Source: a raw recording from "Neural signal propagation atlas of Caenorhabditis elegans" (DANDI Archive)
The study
The authors activate single head neurons one at a time with light while imaging calcium across the head, to measure how signals pass between neurons and compare this with the anatomical wiring.

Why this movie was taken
It is one excerpt of many recordings collected to build the atlas; it was not chosen for what it shows. An immobilized, awake L4 larva (worm 98, wild-type background, AML462) expresses nuclear GCaMP6s (brighter when calcium is higher) and the light-activated actuator GUR-3/PRDX-2 in its neurons. Left: fluorescence; small spots are neuronal nuclei, much larger blobs probably not neurons. Right: dF/F against about the first 8 s, orange up, blue down, saturating at ±86%, each frame averaged with the one before. Movement gives paired orange and blue edges. A ring marks the laser's aim from 3 s before a pulse, red during it. Two-photon pulses: IL1DL, 7.6-8.1 s; an unidentified neuron, 38.4-38.9 s. A flash only during a pulse can be artefact. Each frame is a maximum projection of about 25 planes, 2 volumes/s, 59 s, so depth is lost. No motion or bleaching correction; scale not recorded; view may be rotated or mirrored.

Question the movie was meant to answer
Does calcium change in the targeted neuron or in other neurons around each pulse, and if so where, when and in which direction?

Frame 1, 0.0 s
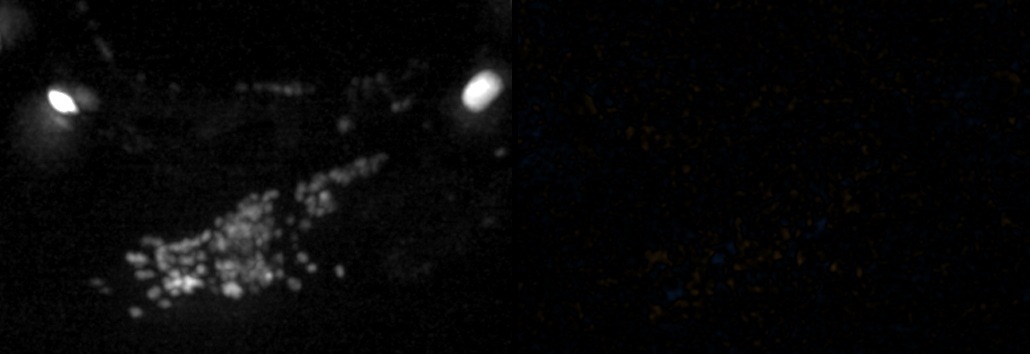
The head ganglia of an awake, immobilized L4 worm hold most of its neurons, packed around the nerve ring, the neuropil where they exchange chemical and electrical signals. GCaMP6s sits in their nuclei, so the crowded spots are cell nuclei rather than the neurites and synapses where signals pass. Nuclear calcium follows activity with a lag, and many C. elegans neurons show graded, seconds-long changes rather than brief all-or-none spikes. The nuclei taper on one side into a narrow chain, probably the retrovesicular ganglion running into the ventral cord. The two very bright, large bodies well away from them are probably not neurons.

GUR-3 with PRDX-2 lets light depolarize a chosen neuron. The first target, IL1DL, is an inner labial neuron known from other work to be mechanosensory and to synapse onto head muscles and other head neurons. Pulsing it tests whether its own calcium rises and whether partners follow, up or down.

For now no neuron is being driven. Nuclei differ in brightness, which mixes resting calcium with indicator expression, but dF/F shows only faint, scattered changes of both signs. The network is near its reference level, as expected inside the baseline window, so weak spontaneous activity cannot be ruled out.

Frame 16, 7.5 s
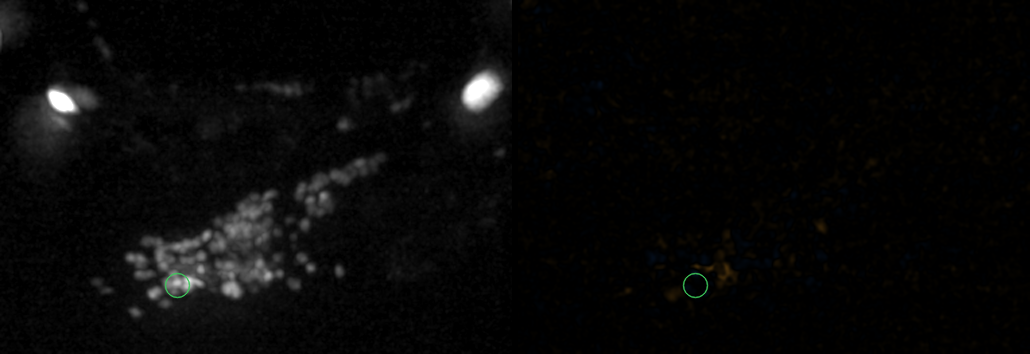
The head network stays close to rest for most of this interval: from 1 to 6 s the nuclei hold their brightness, and the faint dF/F specks come and go without building up in any one cell. IL1DL, now under the laser's aim, shows no calcium change inside the ring, so it goes into its pulse from a quiet baseline.

At 7.5 s a weak rise appears beside the target, across a small group of crowded nuclei or the tissue between them on the side toward the main ganglion, with fainter spots elsewhere. The ring does not yet mark the pulse as on, so this is probably spontaneous activity or a slight tissue shift, although the patch lacks an equally strong decrease alongside it. Because each volume takes about half a second and the pulse is due at 7.6 s, early laser-related signal cannot be fully excluded. A single frame cannot settle this. If the patch grows later, its start here would weaken the case that IL1DL drove it.

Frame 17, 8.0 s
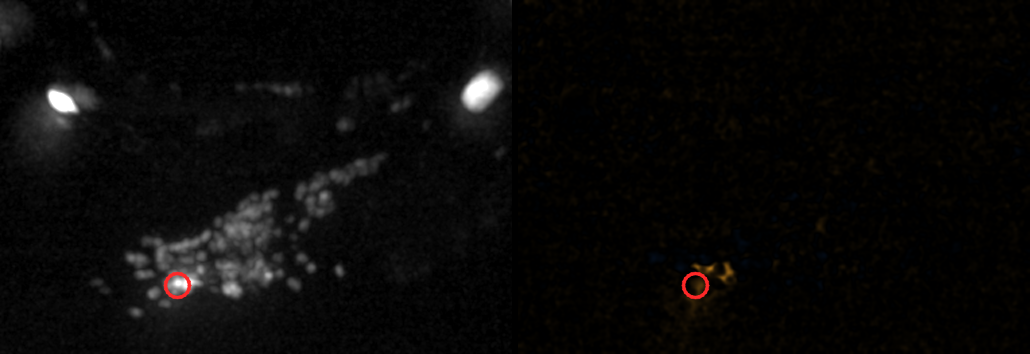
IL1DL is now under the laser: its nucleus jumps by about half within one volume, and a weak dF/F rise appears inside the ring, where there was none half a second earlier. Light acting through GUR-3/PRDX-2 should depolarize the cell and let calcium in. However, a jump this sudden is fast for nuclear GCaMP6s, and a faint haze also spreads just outside the ganglion beside the target, away from obvious nuclei, so stray pulse light explains it at least as well. Targets in other recordings of this dataset flash during their pulses in the same way, including some whose calcium does not rise afterwards. Only a rise that outlasts the pulse will show that IL1DL itself responded.

The neighbouring patch keeps the same place and shape, so it was not single-frame noise, but it looks stronger only because two raised volumes are now averaged; its own brightness is no higher than at 7.5 s. It runs between and around several nuclei that stay dark in dF/F, so it probably comes from a dim cell among them, glow from another depth or slight displacement. Because it was visible before the ring marked the pulse, it cannot be assigned to synaptic drive from IL1DL. Elsewhere the head neurons stay near baseline, with no clear spread or inhibition yet.

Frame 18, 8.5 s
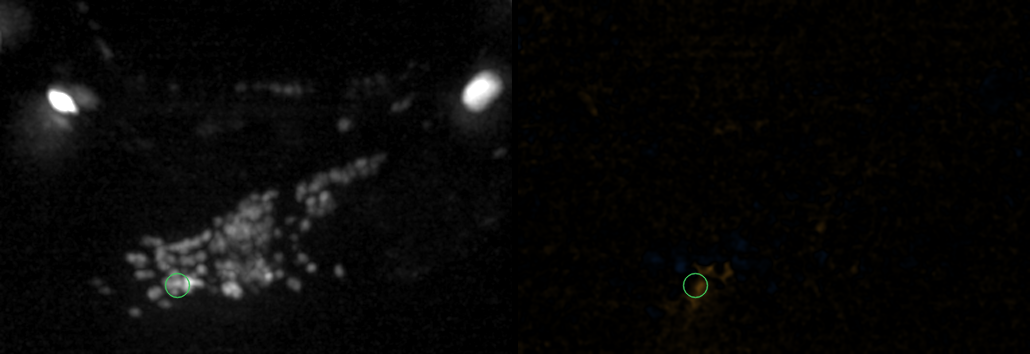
The laser is now off, and IL1DL loses all of its brightening within one volume, ending slightly below its resting level. GCaMP6s usually takes a second or more to dim as calcium is cleared, so such a complete collapse means that the flash at 8.0 s was mostly pulse light rather than calcium. The weak dF/F that remains inside the ring is what averaging with the pulse volume leaves, because the nucleus itself is no longer bright. IL1DL therefore shows no sign yet of calcium that outlasts the light.

The neighbouring patch is also nearly back to rest in this volume, and its faint trace in dF/F is again the average with the one before. It was raised for only two volumes, beginning before the ring marked the pulse, so it is not a sustained response in a partner neuron; a brief shift or spontaneous flicker is likelier. Faint decreases appear across nearby nuclei on the other side of the target. They probably reflect a slight tissue shift, though weak inhibition is possible. No other head neuron clearly responds yet.

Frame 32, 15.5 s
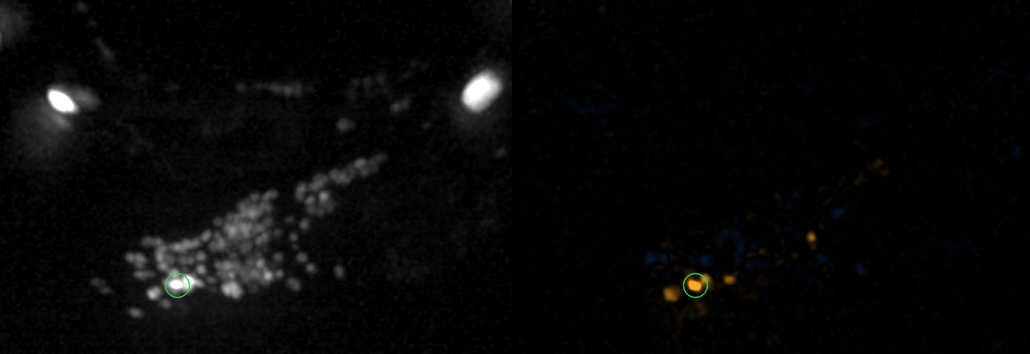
Two separate calcium responses follow the pulse. At 9.0 s, within about a second of the light ending, a dim neuron toward the rear of the head ganglion roughly triples in brightness in a single volume, with a smaller spot touching it, and by 15.5 s it has lost about half of that rise. No other neuron has jumped so abruptly. Its timing fits a signal from IL1DL or from another cell reached by the light, but one trial cannot exclude spontaneous activity.

IL1DL sits slightly below rest until about 11 s, then climbs steadily and reaches the top of the display range by about 14.5 s. The rise begins about 3 s after the pulse, and neighbouring nuclei hold still, so this is real calcium entry rather than flash or movement. A dim neuron beside it toward the main ganglion starts rising within the same second, so their order cannot be told; the one on the opposite side also rises but swings from volume to volume. In other recordings of this dataset, four of nine pulses were followed by a similar climb in the target, starting 1.5 to 3 s after the light, while almost no other neuron did this. Delayed drive by the light is therefore likelier than coincidence, but slow GUR-3/PRDX-2 signalling and network feedback remain open as the cause. A nucleus deeper in the ganglion is about a fifth dimmer by 15 s, too weak and too uncertain in onset to call inhibition.

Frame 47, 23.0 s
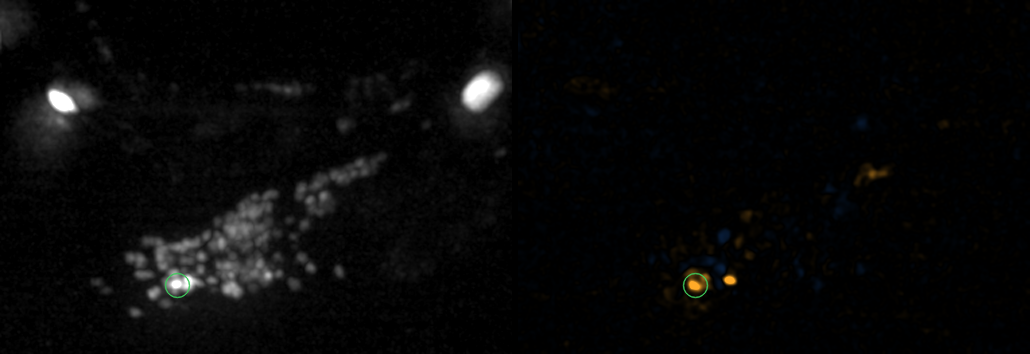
IL1DL, or the cell at its aim point, has gone from a climb to a sustained high-calcium state: its nucleus stays at the top of the display range for over 7 s, so its true peak and any slow decline beneath that ceiling cannot be read. Calcium entry may be continuing, through lasting GUR-3/PRDX-2 signalling or persistent activity, but a large rise that is cleared slowly could look similar; in worm touch neurons the cell-body signal of a related slow GCaMP can take about 30 s to halve (PMC10542313).

The two flanking neurons now part ways. The dim one toward the main ganglion climbs to more than three times its resting brightness by about 20 s and holds near that level, while the one on the opposite side weakens from about 17 s and fluctuates. This weakens the idea of one input shared by all three; the persistent neighbour could be a follower of the target, but coupling is unproven.

Other cells begin slower changes. Nuclei in the chain toward the nerve cord brighten from about 17 s, and because the chain does not move this is probably calcium; an isolated nucleus beyond it and two nuclei deeper in the ganglion follow. Two other deep nuclei, and a dim cell outside the main ganglion, have each lost about 30% by 23 s. Since nuclei in general keep their brightness, this may be falling activity rather than bleaching. The rear neuron's response is nearly gone by 23 s.

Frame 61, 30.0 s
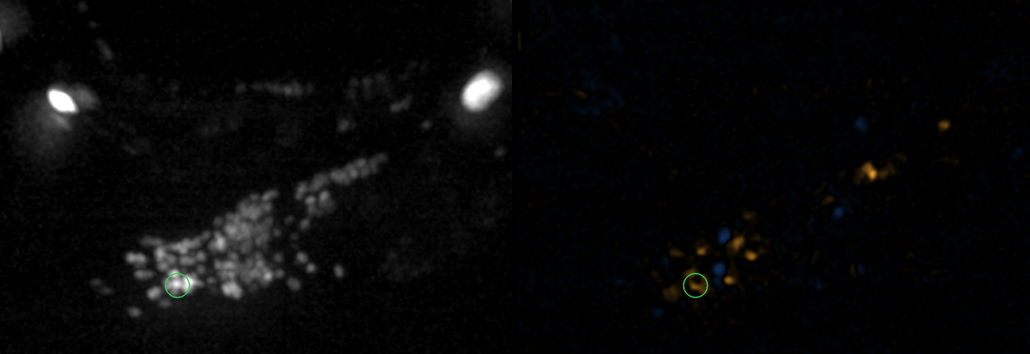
The high-calcium state in IL1DL, or the cell at its aim point, is ending without any new stimulus. Its core stays at the top of the display range until about 24.5 s, so the start of the decline is hidden; by 30 s the nucleus is only about a third above rest. A decline over several seconds fits calcium entry shutting down gradually, with pumps and GCaMP6s decay setting part of the tail. The neighbour toward the main ganglion also falls, losing about half of its rise by 30 s, which keeps coupling or shared input plausible.

Activity meanwhile builds elsewhere: two nuclei deeper in the ganglion brighten steadily, and the chain toward the nerve cord and the isolated nucleus beyond it reach more than twice their early brightness. Two deep nuclei have now lost about 40% of theirs, and the dim cell outside the ganglion about a third. The tissue has shifted by only a small fraction of a nucleus and most other nuclei keep their brightness, so sideways drift and bleaching are poor explanations, although a change of depth is not excluded. These slow changes, up and down, began from several seconds to about 12 s after the pulse, or in some of the falling cells at a time too gradual to fix, so they probably reflect ongoing network dynamics rather than direct drive.

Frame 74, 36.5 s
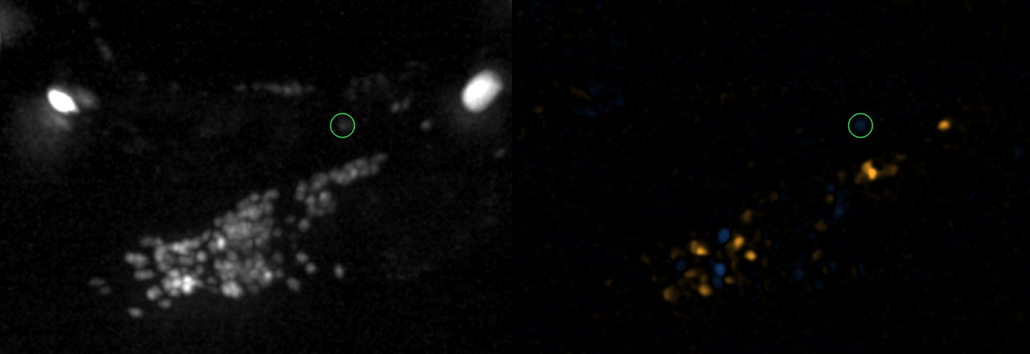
The head network goes on shifting its activity with no laser on, so none of these changes can be a direct response to light at this moment. Deep in the ganglion, two neurons stay elevated, a third climbs clearly from about 30 s to roughly half above rest, and the first target's neighbour fades, so nearby cells follow separate time courses. The chain toward the nerve cord and the isolated nucleus beyond it keep rising, the latter to about three times its early brightness, which supports sustained calcium rather than brief movement.

IL1DL itself continues to fade toward rest. The signal that builds beside it from about 33 s comes from a separate nucleus pressed against it, which ends more than half above its early level, so this is a different cell becoming active and not a second response of the target. Two deep nuclei stay at little more than half their early brightness; with most nuclei unchanged and almost no displacement, lowered activity is likelier than bleaching or drift.

The next target, a dim cell outside the main ganglion, has sunk slowly since about the first 10 s and is already nearly 40% below its early reference when the ring arrives. A later rise must therefore be judged against this lowered level.

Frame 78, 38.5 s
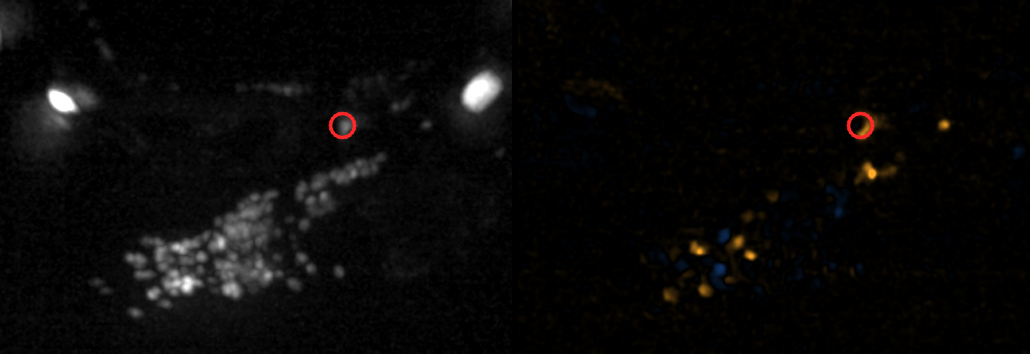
The second target is now under the laser, and its dim nucleus nearly triples in brightness within one volume, having stayed about 40% below its early reference through 38.0 s. GUR-3/PRDX-2 activation could be starting calcium entry, but the timing fits pulse light equally well. The dF/F rise forms a crescent at the cell's edge and a haze just beyond it, rather than filling the nucleus, because averaging with the preceding lowered volume cancels most of the change at the cell's centre; the haze resembles the stray light beside IL1DL. The next few volumes, with the laser off, should separate calcium from flash.

No other neuron clearly responds yet. The raised cells in the chain, the isolated nucleus beyond it and several deep ganglion neurons were already active before the pulse and continue much as they were, as do the two nucleus-sized decreases. A weaker decrease near the base of the chain also predates the light, so it cannot be inhibition driven by this target.

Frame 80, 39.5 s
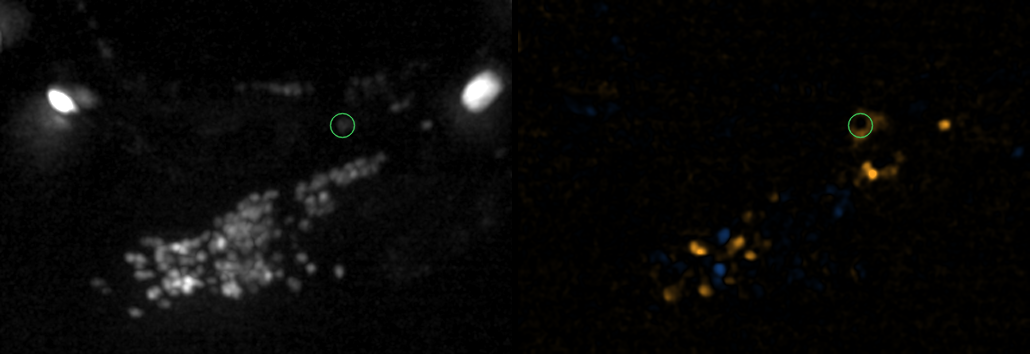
The second target shows no calcium response that outlasts its pulse. Its nucleus stays bright while the laser is on at 39.0 s but is no brighter than at 38.5 s, so the stronger dF/F there mainly reflects two pulse volumes being averaged together, not calcium building up. Once the laser is off, the nucleus drops back to a faint glow within one volume, much faster than GCaMP6s normally dims. The weak crescent and the haze beyond the cell fade together, and averaging with the last pulse volume could account for what remains. This favours pulse light, although a small calcium rise hidden under the flash is possible. IL1DL behaved similarly before its late climb, so a delayed response here remains open.

No follower neuron is evident yet. The chain cells, the isolated nucleus and the active deep neurons hold their earlier rises, and the two deep decreases persist, so the pulse has not visibly redirected the ongoing network activity.

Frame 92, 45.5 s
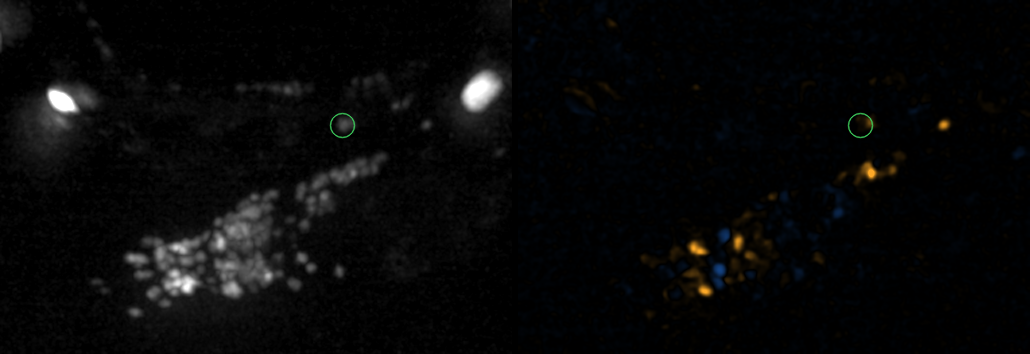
The second target now shows a slow calcium rise rather than a flash. Once the light is off its nucleus sits at the lowered level it had before the pulse, confirming that the pulse-time brightening was mostly light. At 41.5 to 42.5 s one edge brightens while the opposite side stays low, which suggests a small shift. From about 43 s, some 4 s after the pulse, the nucleus as a whole brightens; it recovers its early reference by about 44.5 s and by 45.5 s is modestly above it, about double its pre-pulse brightness. Neighbouring cells hold their positions, so the shift does not explain this, although a change of depth cannot be fully excluded. The delay resembles IL1DL's and suits slow signalling set off by GUR-3/PRDX-2, while recovery from the earlier low level could contribute.

No follower is clear. The chain cells and the isolated nucleus keep their elevated calcium, and the two deep decreases persist. One deep neuron goes on climbing to about twice its early brightness, a trend that began before the pulse. A nucleus at the ganglion's margin flickers between volumes without a lasting fall. Fine patches across the ganglion come and go together, more like slight tissue movement than synaptic spread.

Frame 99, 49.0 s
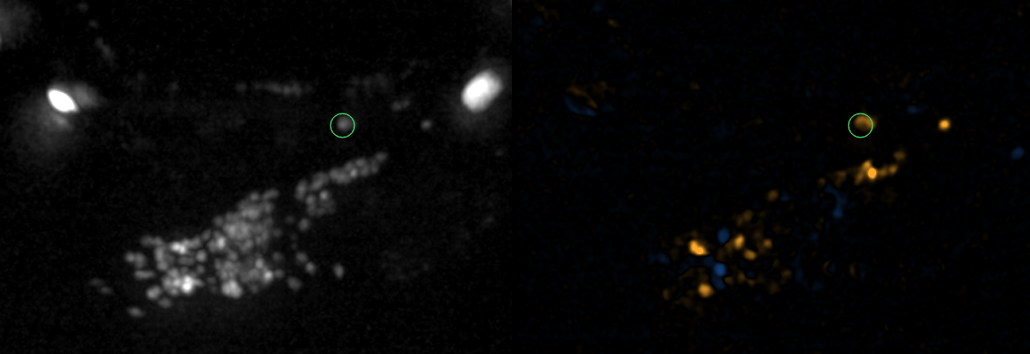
The second target climbs to a high-calcium state about 7 to 10 s after its pulse. Its dF/F spreads from one edge at 45.5 s to most of the nucleus by 48 s, and by 49 s the nucleus is about 65% above its early reference and nearly three times its pre-pulse level. No matching decrease appears on the opposite side and the surrounding cells stay in place, so calcium is a much better explanation than displacement. Slow signalling downstream of GUR-3/PRDX-2 could produce such a late climb, as could network input or spontaneous activity. IL1DL's similar delay, and comparable late climbs in some targets of other recordings in this dataset, favour an effect of the light, but not one particular cause of the delay.

No follower stands out. The chain cells and the isolated nucleus were raised beforehand and hold, and one deep neuron reaches its highest level so far, about twice its early brightness, at about 47 s. A nucleus in the middle of the ganglion has climbed gradually from about 10% above rest before the pulse to about 50%, but its rise seems to begin around or slightly before the light, so the target cannot be assumed to drive it. The two deep decreases persist, with no new inhibition.

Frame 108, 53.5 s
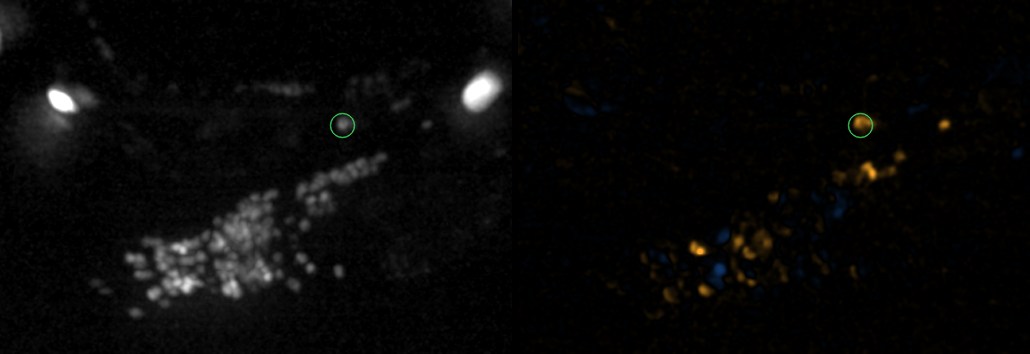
The second target holds its high-calcium state instead of decaying. It stops climbing at about 49 to 50 s and stays about 80% above its early reference through 53.5 s, about 15 s after the pulse. Calcium entry therefore probably continues, although slow clearance and slow GCaMP6s decay could sustain part of the signal.

As the target levels off, the rest of the network turns. The chain cells and the isolated nucleus beyond it each lose roughly a quarter of their rise, two active deep neurons start to fall, and one of the two deep decreases begins to recover while the other persists. In the middle of the ganglion, a nucleus that had been flat brightens to about 25% above rest, the one beside it stays raised, and a few near them rise slightly. The nuclei have hardly moved sideways, so displacement is a poor explanation, but glow from other depths could shape the patchy dF/F. Several cells changing direction together suggests a shift in network state. It comes about 10 s after the light, so it could be a late consequence of the target's activity or a spontaneous transition, and I would not call any of these cells a follower. There is no new inhibition.

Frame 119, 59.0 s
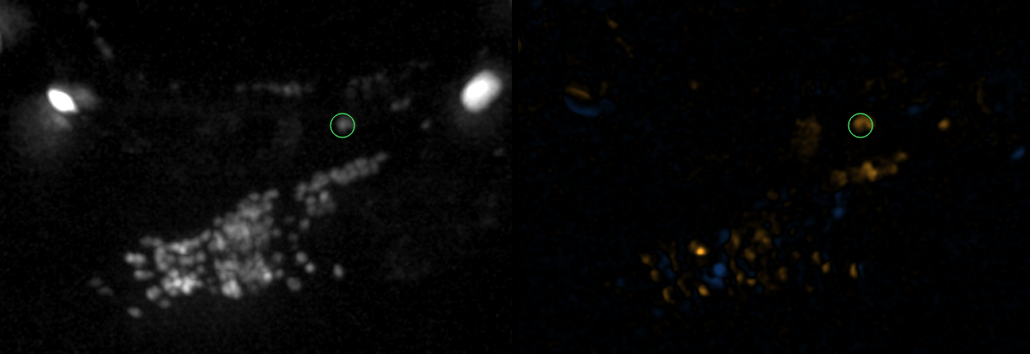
The second target begins to relax from its high-calcium state. Its nucleus stays near 80% above its early reference until about 57 s and is still about 50% above it at 59 s, 20 s after the pulse. Such a slow decline suggests calcium entry is tapering rather than stopping abruptly.

The network keeps unwinding around it. The chain cells and the isolated nucleus continue the decline that began at about 49 s and by 59 s have lost about half of their rise. The active deep neurons fall too: even the one that still stands out most has given up more than half of its peak rise. The mid-ganglion cluster shrinks back toward patches, giving no support for a lasting follower response. One deep decrease persists, while the other has recovered about half of its loss. Since most of these changes were under way before the second pulse, their reversal probably belongs to ongoing network activity, though a late effect of the target is possible.

A diffuse rise grows over the last second between the target and the ganglion, in tissue without clear nuclei. It is probably non-neuronal tissue moving into focus. Overall, both targets showed delayed, sustained rises; no follower or inhibition can be firmly assigned to either pulse from single trials.

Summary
The head ganglia form a recurrent network in which neurons pass graded signals through synapses and gap junctions. GUR-3/PRDX-2 lets light excite one cell, and nuclear GCaMP6s reports calcium in all of them with a lag. The network began near baseline (0-7 s). IL1DL brightened during its pulse (8.0 s) and lost all of it by 8.5 s, so this was mostly light. A rear neuron tripled in one volume at 9.0 s and faded over the next 10 s or so. IL1DL, or the cell at its aim point, climbed from 11-11.5 s together with a neighbour, stayed at the top of the display range from about 14.5 to 24.5 s and was back near rest by 38 s. From about 16-20 s, deep neurons, chain cells and an isolated nucleus rose slowly without new light, while two deep nuclei and the future second target dimmed by about 40-50%. That target flashed at 38.5-39.0 s, fell back at once, rose from about 43 s and stayed high until about 57 s. Around 46-50 s the slow rises elsewhere began to reverse.

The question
Partly. Both targets increased their calcium, but late: IL1DL about 3 s after its pulse ended, the second target about 4 s after. Brightening during the pulses collapsed within a volume and looks like light. In other recordings of this dataset, four of nine pulses gave a similar climb in the target, starting 1.5-3 s after the light and almost never seen in other neurons at that time, so these delayed rises are probably evoked. The rear neuron (9.0 s) and IL1DL's neighbour (11-30 s) are candidate followers of the first pulse, both increases; the neighbour started with the target, so it may instead share its input or have been reached by light. The second pulse had no clear follower. The decreases began slowly, some at about the time of the first pulse or before it, and cannot be assigned to either pulse. Single trials cannot separate evoked from spontaneous activity in non-targets.

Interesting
First, both targets rose seconds after light ended and stayed high for 10 s or more. Confidence is high for the rises, moderate that light caused them, low for why they are late. GUR-3 need not be slow: in I2 neurons, where it serves light sensing, blue light raises calcium almost at once (PMC9521893). Slow build-up after a brief pulse, persistent activity or the nuclear indicator could add the delay. Repeat with sham pulses, animals lacking the actuator, and synaptic transmission blocked (unc-13, unc-31).

Second, IL1DL's neighbour rose within the same second and declined over the same period. Gap-junction coupling, shared input or scattered light are possible; confidence is low. Identify it with NeuroPAL, stimulate each cell separately and repeat in innexin mutants.

Third, the slow rises and falls developed over tens of seconds in opposed groups, and several reversed together around 46-50 s, as the second target reached its plateau and a quiet mid-ganglion nucleus became active. Sideways drift and bleaching are poor explanations, because nuclei moved very little and most kept their brightness; a change of depth is not excluded. This could be a spontaneous change of network state or a late effect of the pulse; confidence is low. Record longer without light, with a calcium-insensitive red nuclear marker and three-dimensional tracking of individual nuclei.

